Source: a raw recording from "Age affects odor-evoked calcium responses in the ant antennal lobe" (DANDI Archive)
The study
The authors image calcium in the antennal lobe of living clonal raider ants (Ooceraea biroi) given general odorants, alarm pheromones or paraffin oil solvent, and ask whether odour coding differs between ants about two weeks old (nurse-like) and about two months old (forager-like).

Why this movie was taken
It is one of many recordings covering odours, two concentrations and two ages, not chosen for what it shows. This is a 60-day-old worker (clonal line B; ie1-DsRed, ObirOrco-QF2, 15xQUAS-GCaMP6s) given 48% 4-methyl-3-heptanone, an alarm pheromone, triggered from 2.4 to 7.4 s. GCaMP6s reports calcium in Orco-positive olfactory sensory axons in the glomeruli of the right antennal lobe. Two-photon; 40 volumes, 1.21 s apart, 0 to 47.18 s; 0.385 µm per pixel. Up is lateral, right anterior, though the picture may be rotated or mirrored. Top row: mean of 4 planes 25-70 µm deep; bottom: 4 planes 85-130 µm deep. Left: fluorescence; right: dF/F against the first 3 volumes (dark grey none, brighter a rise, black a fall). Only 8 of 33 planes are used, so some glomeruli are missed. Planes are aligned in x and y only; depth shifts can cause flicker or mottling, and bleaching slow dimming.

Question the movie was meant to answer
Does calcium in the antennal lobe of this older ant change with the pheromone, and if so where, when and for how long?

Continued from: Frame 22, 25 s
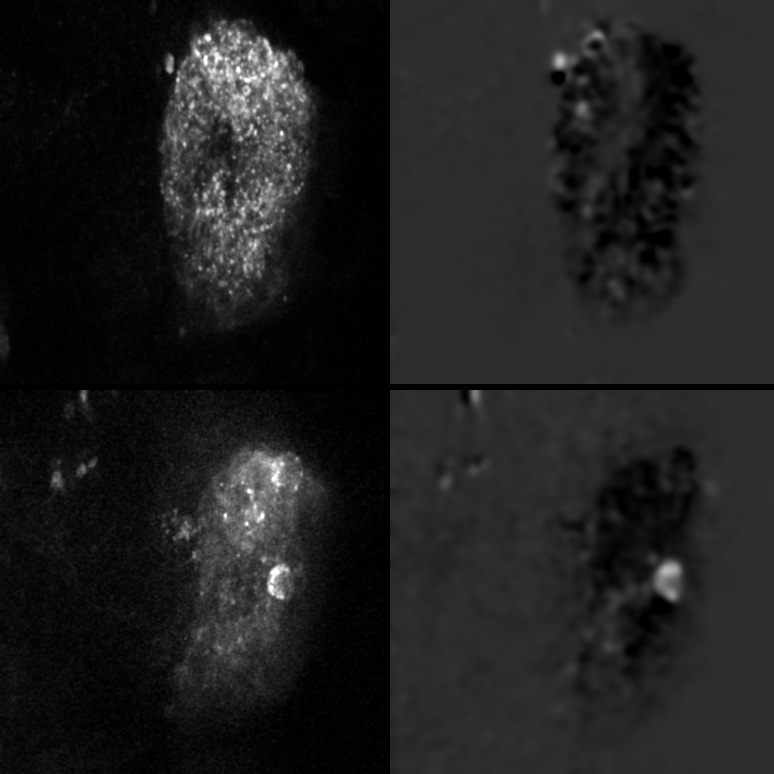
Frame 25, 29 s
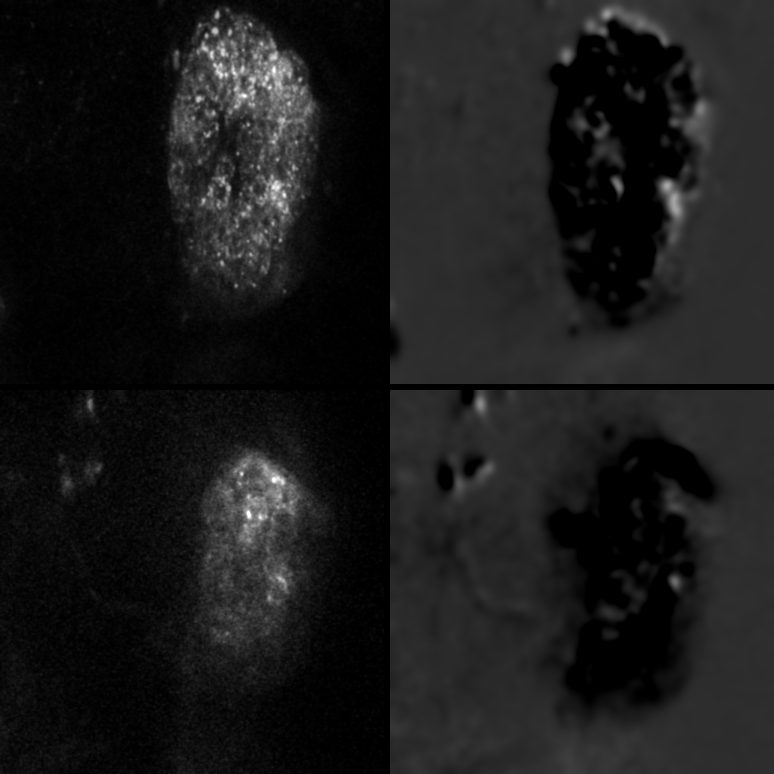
The responding glomerulus held its calcium plateau until at least 28 s, more than 20 s after the trigger ended, and then a sudden brain movement disrupted the view. Through 28 s its GCaMP6s-bright rim and dF/F barely changed, so the sensory axons were probably still driven or slow to clear calcium. By 29 s only a small bright fragment and patchy terminals remain near its place. The deep lobe has simultaneously lost its lateral rim, posterior terminals and medial end, so this is displacement, not the response switching off.

The superficial lobe has darkened broadly too, but terminals along its anterior margin brightened, one cluster lying almost directly above the glomerulus. As at 12 s, part of the active glomerulus may have risen into shallower planes, though naturally bright tissue would look similar.

This lurch, after a long calm and well past the trigger, shows that the ant also moves without pheromone onset; lingering odour could still contribute.

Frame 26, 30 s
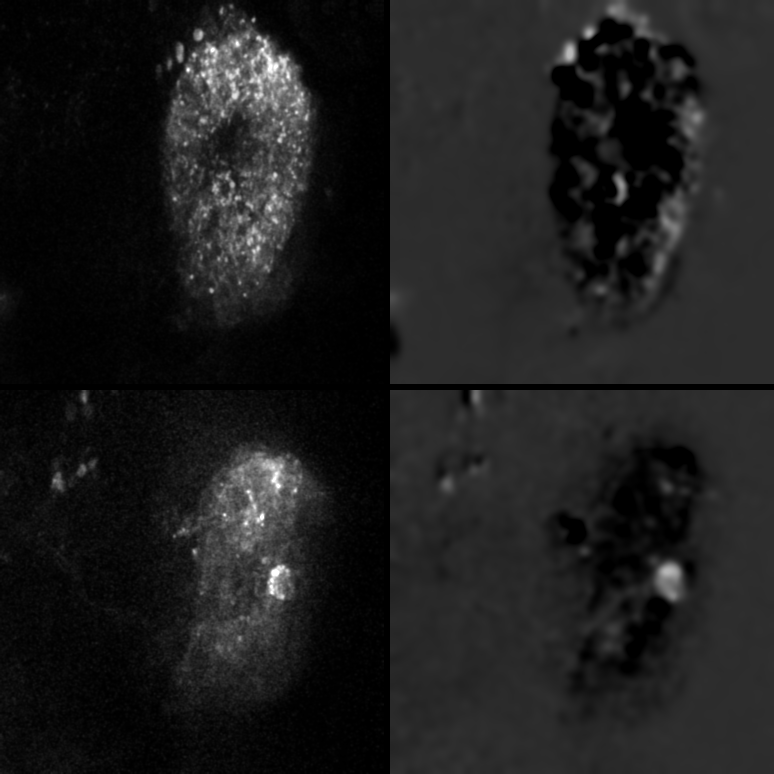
The responding glomerulus still holds strongly raised calcium about 23 s after the trigger ended, so its breakup at 29 s was movement and the response had not switched off. The deep lobe slid partway back within one volume, regaining its medial half and some of its lateral rim, and the glomerulus reappeared midway along the anterior edge with its GCaMP6s-bright rim and filled dF/F profile. The terminals beside the posterior edge are only partly back, so the depth is not fully restored and the glomerulus's amplitude should not be read as renewed firing.

As it returned below, the compact superficial cluster above it faded into a diffuse anterior band. That fits part of the active glomerulus having risen at 29 s, without proving it. A small ring of terminals in the central superficial lobe shows a rise along only one side, as at 29 s, which suggests displacement more than a second response.

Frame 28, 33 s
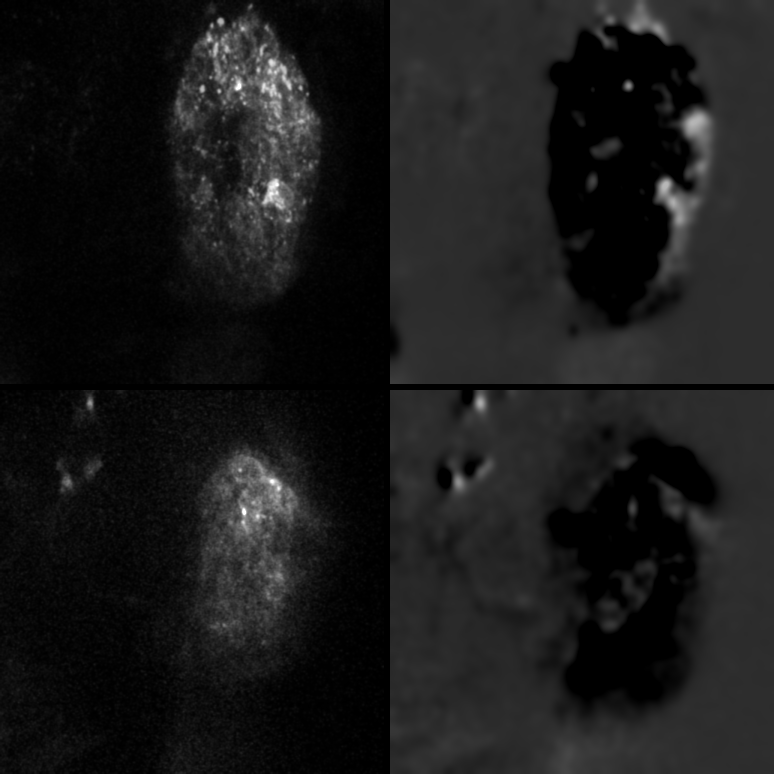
The responding glomerulus is still calcium-loaded about 25 s after the trigger ended, but the largest lurch since 12 s has probably carried it out of the deep planes and into the shallow ones. At 31 s it held its place, smaller and somewhat weaker, while the rest of the deep lobe dimmed and the superficial lobe moved back toward baseline. One volume later it is gone below, and a compact, GCaMP6s-bright cluster of terminals stands out in the superficial lobe at almost exactly the same lateral and anterior position.

The surrounding superficial tissue has lost its granular terminals and become streaky and dim medially, more like deeper lobe. This is the strongest support yet for the upward shift suggested at 8, 12 and 29 s, although the glomerulus was not tracked through the intervening depths.

The separate rise on the anterolateral margin recalls the one at 12 s, and probably reflects displaced tissue. The widespread loss fits movement, not inhibition.

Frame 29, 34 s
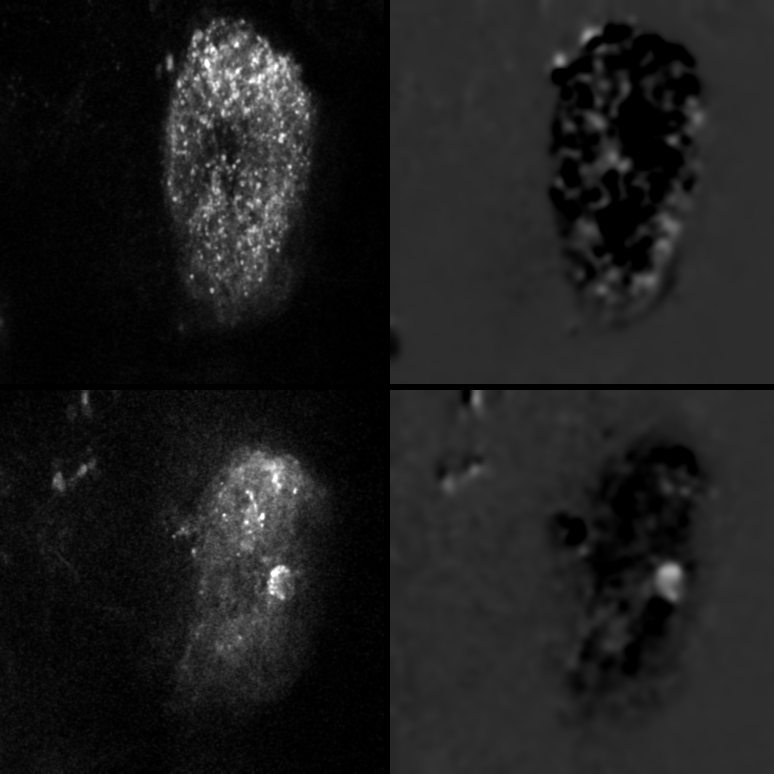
The responding glomerulus is still calcium-loaded more than 26 s after the trigger ended; as the brain slid back, it returned to the deep planes. GCaMP6s again outlines it midway along the deep lobe's anterior edge, while the superficial cluster above that position has vanished and fine, granular terminals have returned there. This exchange within one volume strengthens the upward-shift reading. Both profiles are brightest on their posterior side with a dimmer rounded part anteriorly, which also fits one structure seen at two depths, though a naturally bright superficial glomerulus is not fully excluded.

Recovery is incomplete: the lateral rim, the terminals beside the posterior edge and a strip just medial to the glomerulus remain below baseline. Its amplitude therefore cannot distinguish continued axon firing from slow calcium clearance. The superficial anterolateral rise has mostly gone, so it was probably displaced tissue, and no second stable responder has emerged.

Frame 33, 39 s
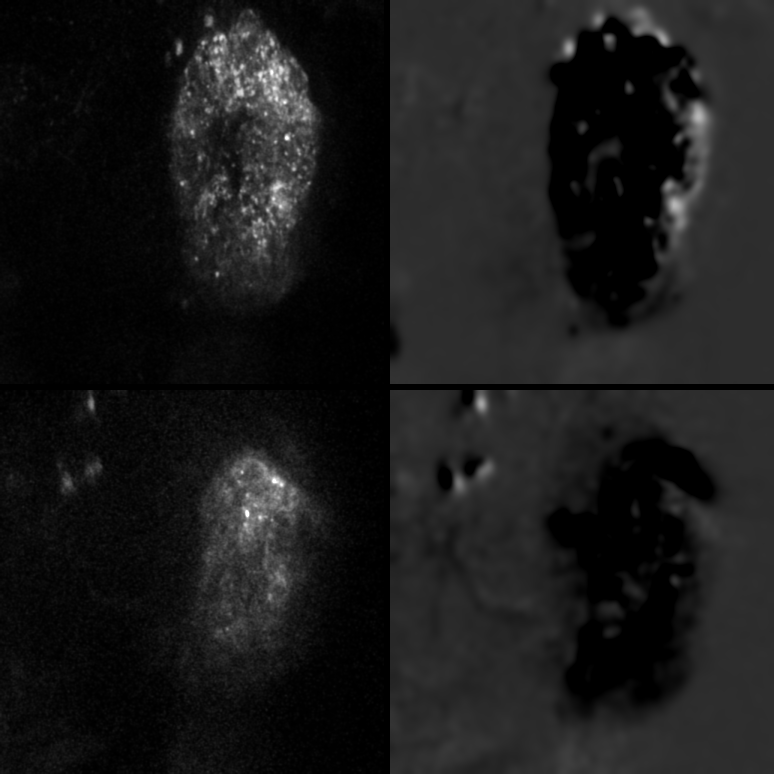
The responding glomerulus kept its calcium raised until at least 38 s, about 30 s after the trigger ended, before another brain movement took it out of the deep planes. From 34 to 38 s the lobe was fairly still, and the glomerulus held its position and GCaMP6s-bright rim with at most slight dimming. Its sensory axons are therefore probably still weakly driven, by lingering pheromone or prolonged receptor activity, or they are clearing calcium very slowly.

By 39 s only faint, scattered terminals remain there, while the lateral rim, posterior terminals and medial end are lost too, so the response has not simply switched off. A bright cluster of terminals has appeared in the superficial lobe at almost the same lateral and anterior position, as at 33 s, again fitting an upward shift. It is looser and merges into a brightened anterior margin, so its identity is less certain. The broad superficial loss, arising within one volume, fits displacement rather than inhibition.

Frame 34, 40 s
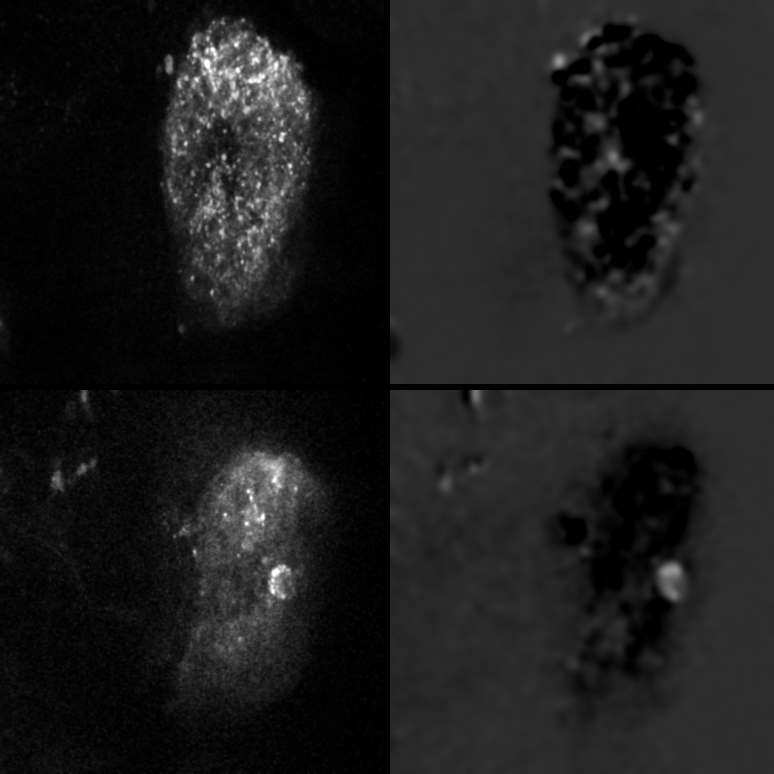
The responding glomerulus still holds raised calcium almost 33 s after the trigger ended, so its loss at 39 s was movement. As the brain slid back within one volume, the deep lobe regained its broad medial half, and the glomerulus returned midway along the anterior edge with a GCaMP6s-bright rim, a dimmer centre and a filled dF/F profile. The looser superficial cluster above it disappeared at the same time, and fine, granular terminals returned there. This exchange repeats the one at 33-34 s, making it more likely that the cluster was the same glomerulus displaced upward.

The lateral deep lobe and the terminals beside the posterior edge remain below baseline, and the superficial loss has broken into mottle, so recovery is incomplete and bleaching may contribute. The glomerulus's strength therefore cannot distinguish weak continued axon firing from very slow calcium clearance. No other glomerulus shows a stable rise.

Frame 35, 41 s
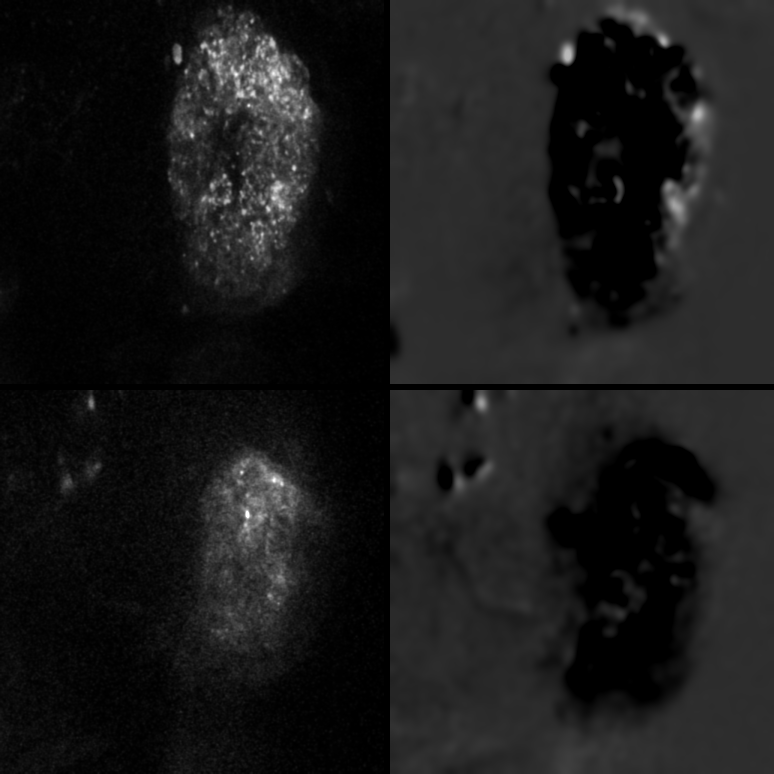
Another brain lurch hid the responding glomerulus about 34 s after the trigger ended, so this volume cannot tell whether its calcium response has stopped. One volume earlier it was a GCaMP6s-bright ring; now only loose, patchy terminals remain midway along the deep lobe's anterior edge. The lobe has simultaneously lost its lateral rim and much of its medial end, far too abruptly for axonal calcium to clear.

In the superficial lobe, a cluster of terminals has brightened almost directly above the glomerulus's former position, repeating the exchanges at 33 and 39 s. Part of the still-active glomerulus has probably risen there, although naturally bright tissue remains possible. The separate anterolateral rise recurs too, and the central superficial ring again shows a one-sided rise, as at 29 s; their return with the lurches points to displacement rather than additional odour responses. Labelled spots posterior to the deep lobe have shifted relative to it, suggesting that the tissue also deformed.

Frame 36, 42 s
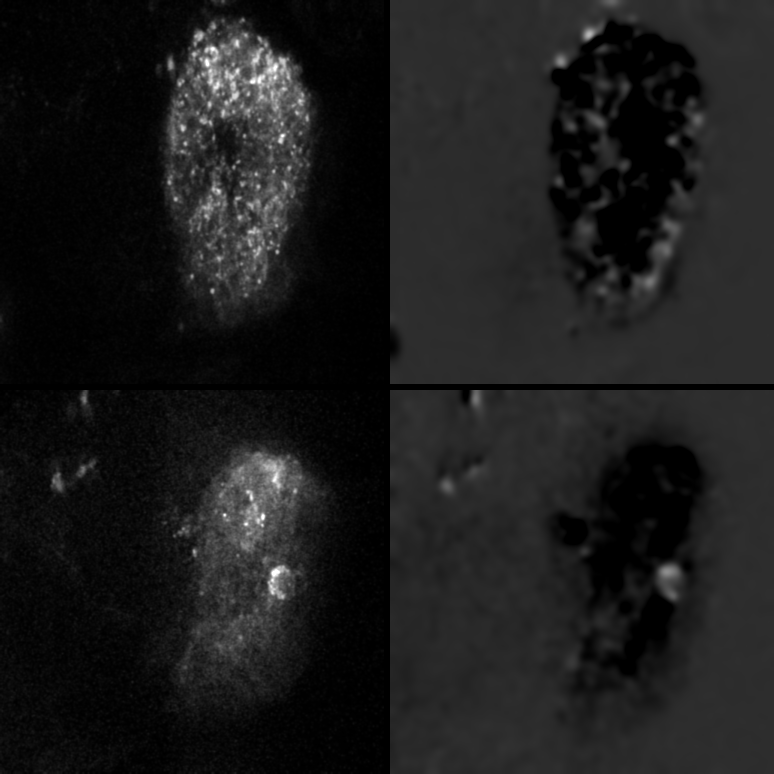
The responding glomerulus still holds raised calcium about 35 s after the trigger ended, so the lurch at 41 s only hid it. As the brain slid back within one volume, the deep lobe regained its medial half, and the glomerulus returned midway along the anterior edge with a GCaMP6s-bright rim, strongest posteriorly, around a dimmer centre. The superficial cluster above it vanished at the same time and fine, granular terminals returned there. This is another such exchange, so one active glomerulus moving between the two depth ranges remains the simplest reading.

The central superficial ring and the anterolateral rise have also gone, which supports displacement over additional odour responses. A diffuse anteromedial superficial rise remains, without a glomerular outline. The lateral deep lobe and a strip medial to the glomerulus are still below baseline, and the posterior terminals are only partly back, so amplitude cannot separate weak continued firing from very slow calcium clearance.

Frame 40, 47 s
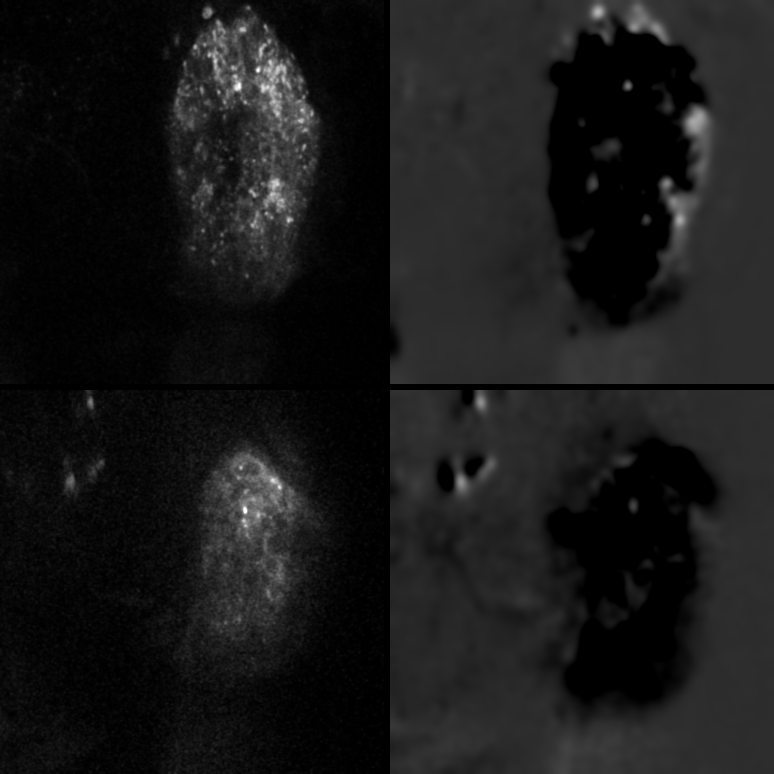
The responding glomerulus kept its calcium raised until at least 46 s, almost 39 s after the trigger ended, so the recording closes without showing the response end. Two lurches hid it, at 44 and 47 s. Between them it returned midway along the deep lobe's anterior edge with its GCaMP6s-bright rim. Its mean dF/F had slipped to about 8%, from about 20% at 40 s, but the surrounding deep lobe had also dimmed, to about two thirds of baseline by 46 s. The glomerulus still stands out far more than at rest, so bleaching and depth drift probably account for much of its fading. At 47 s it is lost along with the lateral rim, posterior terminals and medial end, while a superficial cluster brightens almost directly above it.

The depths did not always move together: at 44 s the deep lobe shifted strongly while the superficial lobe stayed granular, though dimmer, and at 45 s the reverse happened. Sequential scanning of a brief movement would explain this. The 44 s loss was matched by only a faint superficial rise, so the upward-shift reading remains probable, not proven.

Overall, these planes show one convincing, long-lasting responder. Lingering pheromone, sustained receptor activity and slow calcium clearance remain unresolved, and responders in unsampled planes may be missed.

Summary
Pheromone binding to receptor-Orco channels on the antenna makes olfactory sensory neurons fire. Their axon terminals in the antennal lobe then take up calcium, which GCaMP6s reports. In this older worker, one glomerulus midway along the deep lobe's anterior edge probably began responding at about 5 s, and was clearly active by 7 s (mean dF/F about 43%), while the pheromone was still on. Its rim-bright terminals kept gaining after the trigger ended at 7.4 s, were strongest at about 13 s (about 65%), dimmed to about 40% by 19 s, then held a plateau until about 28 s. About half of the early dimming was shared by the surrounding lobe. The glomerulus still stood out at 46 s. Repeated brain movements hid it, including at 6, 8, 12, 29, 33, 39, 41, 44 and 47 s. Each time before the last, it reappeared in the same place. During several lurches a bright superficial cluster appeared above that place, so the glomerulus had probably shifted upward, though its natural label may supply much of that brightness. Surrounding terminals fell below baseline, most likely through depth shifts and bleaching. No second glomerulus showed a stable response; a patch at the deep lobe's anterolateral shoulder brightened between about 8 and 18 s and remains only a candidate.

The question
The movie answers partly. Yes, calcium rose in one glomerulus after pheromone onset: the site has some resting label at 0 s, a candidate rise appears at 5 s, and 7 s shows it clearly. The filled dF/F profiles at 19 and 34 s show that it persisted, and it was last seen at 46 s, so the response lasted at least about 40 s and its end was not recorded. The frames at 8 and 47 s are dominated by movement, so exact onset, amplitude and decay are uncertain. Unsampled planes may hold other responders: in another trial of this pheromone in the same ant, imaged at a different depth of the lobe, both an anterior glomerulus and one at the anterolateral shoulder responded. In this ant's propionic acid trial the same place rose more weakly, by about a quarter, so the site may not be specific to alarm pheromone. One trial without a solvent control cannot settle specificity, and one older ant cannot show an effect of age.

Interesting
1. *The response peaked after the trigger ended and outlasted it by almost 39 s.* Lingering odour, prolonged receptor activity or slow calcium clearance could explain it; in flies, intense odour pulses leave antennal neurons firing after the odour ends (PMC4994068). I am confident that it persisted, but not why. Measuring odour at the antenna, recording sensory spikes and imaging projection neurons would show whether firing continues and reaches downstream cells.

2. *Brain movements came in bouts.* They clustered around the stimulus, paused from about 13 to 28 s, then recurred. They could reflect arousal, antennal activity or haemolymph pumping. A pheromone-specific cause is unlikely: the first lurch coincided with the trigger, this ant lurched similarly when given propionic acid, and it was nearly still in its other pheromone trial. Filming the antennae and body during repeated pheromone and solvent trials would test it.

3. *A strip just medial to the active glomerulus dropped below baseline,* at 19 and 34 s. Local inhibition of neighbouring terminals is possible, but the lateral lobe fell nearly as far, so I favour displaced tissue and bleaching; confidence in inhibition is low. Depth-corrected imaging with a calcium-insensitive marker, with and without GABA-receptor blockers, would separate them.

